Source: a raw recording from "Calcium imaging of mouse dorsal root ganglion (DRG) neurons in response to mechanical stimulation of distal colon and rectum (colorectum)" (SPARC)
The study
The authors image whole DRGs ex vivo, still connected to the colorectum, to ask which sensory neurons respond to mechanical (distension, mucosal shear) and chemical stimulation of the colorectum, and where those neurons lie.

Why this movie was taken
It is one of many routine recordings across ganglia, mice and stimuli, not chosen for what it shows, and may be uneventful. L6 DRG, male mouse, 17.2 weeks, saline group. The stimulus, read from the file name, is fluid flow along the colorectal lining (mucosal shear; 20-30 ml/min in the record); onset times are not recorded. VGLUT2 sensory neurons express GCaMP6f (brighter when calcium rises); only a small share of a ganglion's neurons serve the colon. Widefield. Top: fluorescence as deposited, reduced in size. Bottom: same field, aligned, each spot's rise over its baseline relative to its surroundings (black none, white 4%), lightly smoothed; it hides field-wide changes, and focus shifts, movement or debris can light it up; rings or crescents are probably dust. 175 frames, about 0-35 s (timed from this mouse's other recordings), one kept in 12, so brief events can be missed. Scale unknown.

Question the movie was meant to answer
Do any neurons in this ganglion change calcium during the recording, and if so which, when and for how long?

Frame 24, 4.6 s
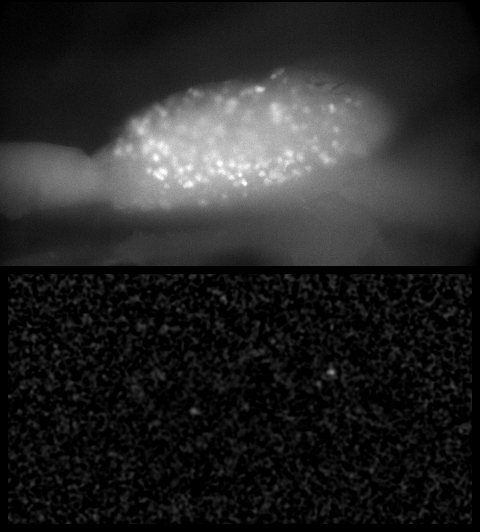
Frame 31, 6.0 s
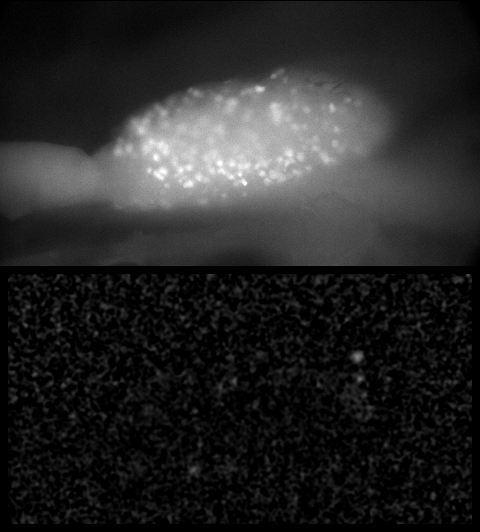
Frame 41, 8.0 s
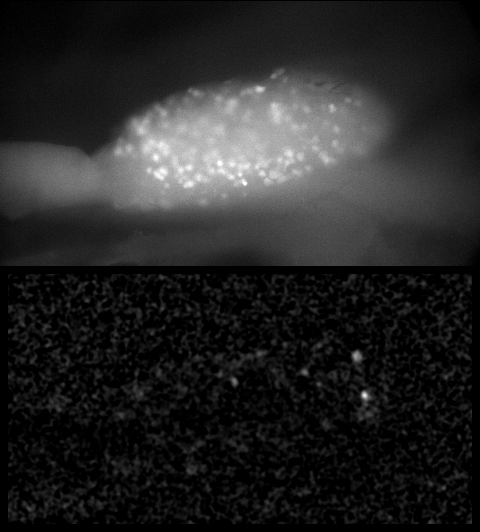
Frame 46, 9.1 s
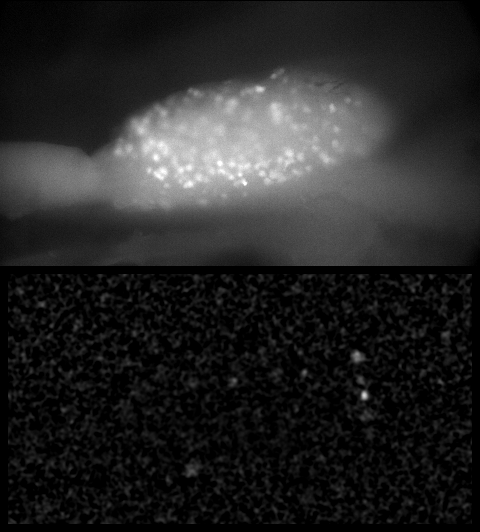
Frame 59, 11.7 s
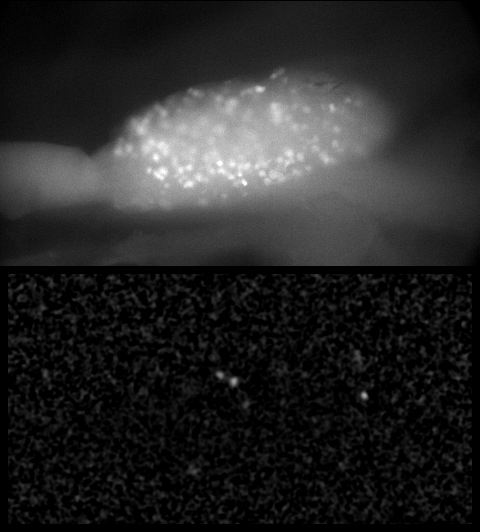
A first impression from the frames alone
One neuron's irregular, long calcium elevation nearly fills the interval in which the ganglion is displaced. Seen: the ganglion shifts slightly at 4.6 s and mostly slides back at 26.6-28 s. This cell rises near 6.6 s, stays up with dips to about 22 s, returns in shorter runs, and its last run ends by about 28.2 s. Inference: if the displacement marks flow, this is the best candidate for a slowly adapting shear afferent that fires irregularly and stops when flow stops. The onset lags the shift by about 2 s and the dips do not track position, which argues against pure movement. A local focus change lasting as long as the displacement remains the main rival.

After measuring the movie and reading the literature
One sensory neuron active while the ganglion is displaced
One nerve cell at the far end of a mouse ganglion stayed bright, with dips, for most of the 22 seconds during which the ganglion sat slightly displaced (probably by fluid flow through the gut), and the same cell also switched on in a recording labelled as probable gut stretching, so it is most simply an ordinary gut stretch-and-flow sensor, although flow timing was not recorded and one recording alone cannot rule out coincidence.

First, what cannot be shown. There is no pump log, no-flow control, nerve block or pressure trace, and no second shear trial at this focal layer. In this movie alone the match between the cell and the displacement is borderline: a circular-shift test gives p = 0.046 to 0.08, uncorrected, for a cell chosen from 9 active spots. The reading rests on one cell in one shear recording.

What is seen is solid. At the pole farthest from the trunk, 1 of 9 active spots is on for 20 of the roughly 22 s in which the ganglion is displaced. It is a soma-sized, single-signed spot in the raw fluorescence, +5.4% over a baseline SD of 0.9%. A weak rise starts near 5 s, the steep rise follows at 6.4 s, and it falls below 2.7% for good at 28.0 s after dips at 22.5 and 26.5 s. A small blip at 3.2 s precedes displacement.

Could processing have made it? The panel's baseline and smoothing did not: the deposited panel shows it with or without registration, and no averaging over cells or projection is involved. Keeping one frame in 12 cannot create a 20 s plateau but can hide or distort spikes, so the dips give no firing rate. Motion is about 0.3 px, 0 of 256 control regions exceeds 0.75%, and the cell recovers although the ganglion settles at a new y position. Against this, the ganglion loses 1-1.5% sharpness near the step, and in a movie with 17-21 px of motion all 16 listed spots brightened, so motion can mimic such a pattern when large.

Other recordings help and hurt. The same soma is active in 1 of 3 others of this ganglion: in probable distension it rises at 5.2-6.0 s and 24.1-24.9 s, each beside a displacement change, though other changes there bring no rise. It is absent from both Lyr2 movies, including the other shear trial. The pole is blurrier there, but at least two other cells are active in both layers, so defocus is possible and unproven.

Stimulus-driven activity is the likeliest cause (about 68%), coincidence next (20%). 'Shear' is untested: flow may also stretch the wall. In probable distension the cell decays and falls silent, which does not fit neatly the authors' muscular-mucosal or LT class. The nearest work opened is PMC6513768, which names and counts such classes; PMC3791392 reports maintained endings activity in maintained stretch. What remains is one time course: a real but ordinary observation.

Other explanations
The 68% is shared between shear-sensitive (muscular-mucosal-like) and stretch-only (flow raises luminal pressure); no measurement here separates them.
1) Spontaneous long activity that coincides, about 20%. For: circular-shift p 0.046-0.08 before correction for 9 spots; neighbour (82,302) is on 12.9 s, only 5.4 s of it in the interval; blip at 3.2 s; absent in Lyr2 shear. Against: rises next to movement in Lyr1_2.
2) Focus or position artefact, about 6%. For: fills the displaced interval; small sharpness loss; 20200616 L5 shows that large motion can make many spots do so (16 of 16). Against: motion here is about 0.3 px, v 17-21 px; 1 of 9 active spots and 0 of 256 control ROIs behave like this; single-signed soma; recovery at a new y position.
3) Tension on nerve or soma rather than the gut ending, about 5%. Untested; needs nerve block.
4) Debris or dust, about 1%: soma-sized, same tissue place in two recordings.

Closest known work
PMC6513768 (opened in part), nearest: same lab, indicator, stimuli; 791 colorectal afferents, 18.4% of L6 cells muscular-mucosal and widespread in L6; Fig 3C plots a typical shear response. Differs: the passages read give no duration or adaptation for shear.
PMC7991386 (opened): same system and classes. Differs: no single-cell flow plateau in the text.
PMC3791392 (opened in part): maintained circumferential stretch of mouse colon gives maintained calcium transients in rectal afferent endings. Same: afferent activity that lasts as long as a mechanical stimulus. Differs: stretch, endings, mucosa removed; no flow, no somata.
Left as new: only the time course in one soma during presumed flow, set beside its own decaying response in probable distension. 7 searches showed no paper on this time course; these match titles and abstracts only.

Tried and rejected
Registration: first attempt failed, a parabola version gave sub-pixel jumps, upsampled version used instead. 20200616 L5 failed the first registration, was registered in a check, but its motion is too large to read. Tested as causes and not supported: dipole from movement, field dimmings, generic brightening. Tested and came out weak: timing lock within the movie. My first draft called Lyr1_2 decisive, dismissed the Lyr2 absence as expected, said there was no matching sharpness change and counted 9 searches; all four corrected here.

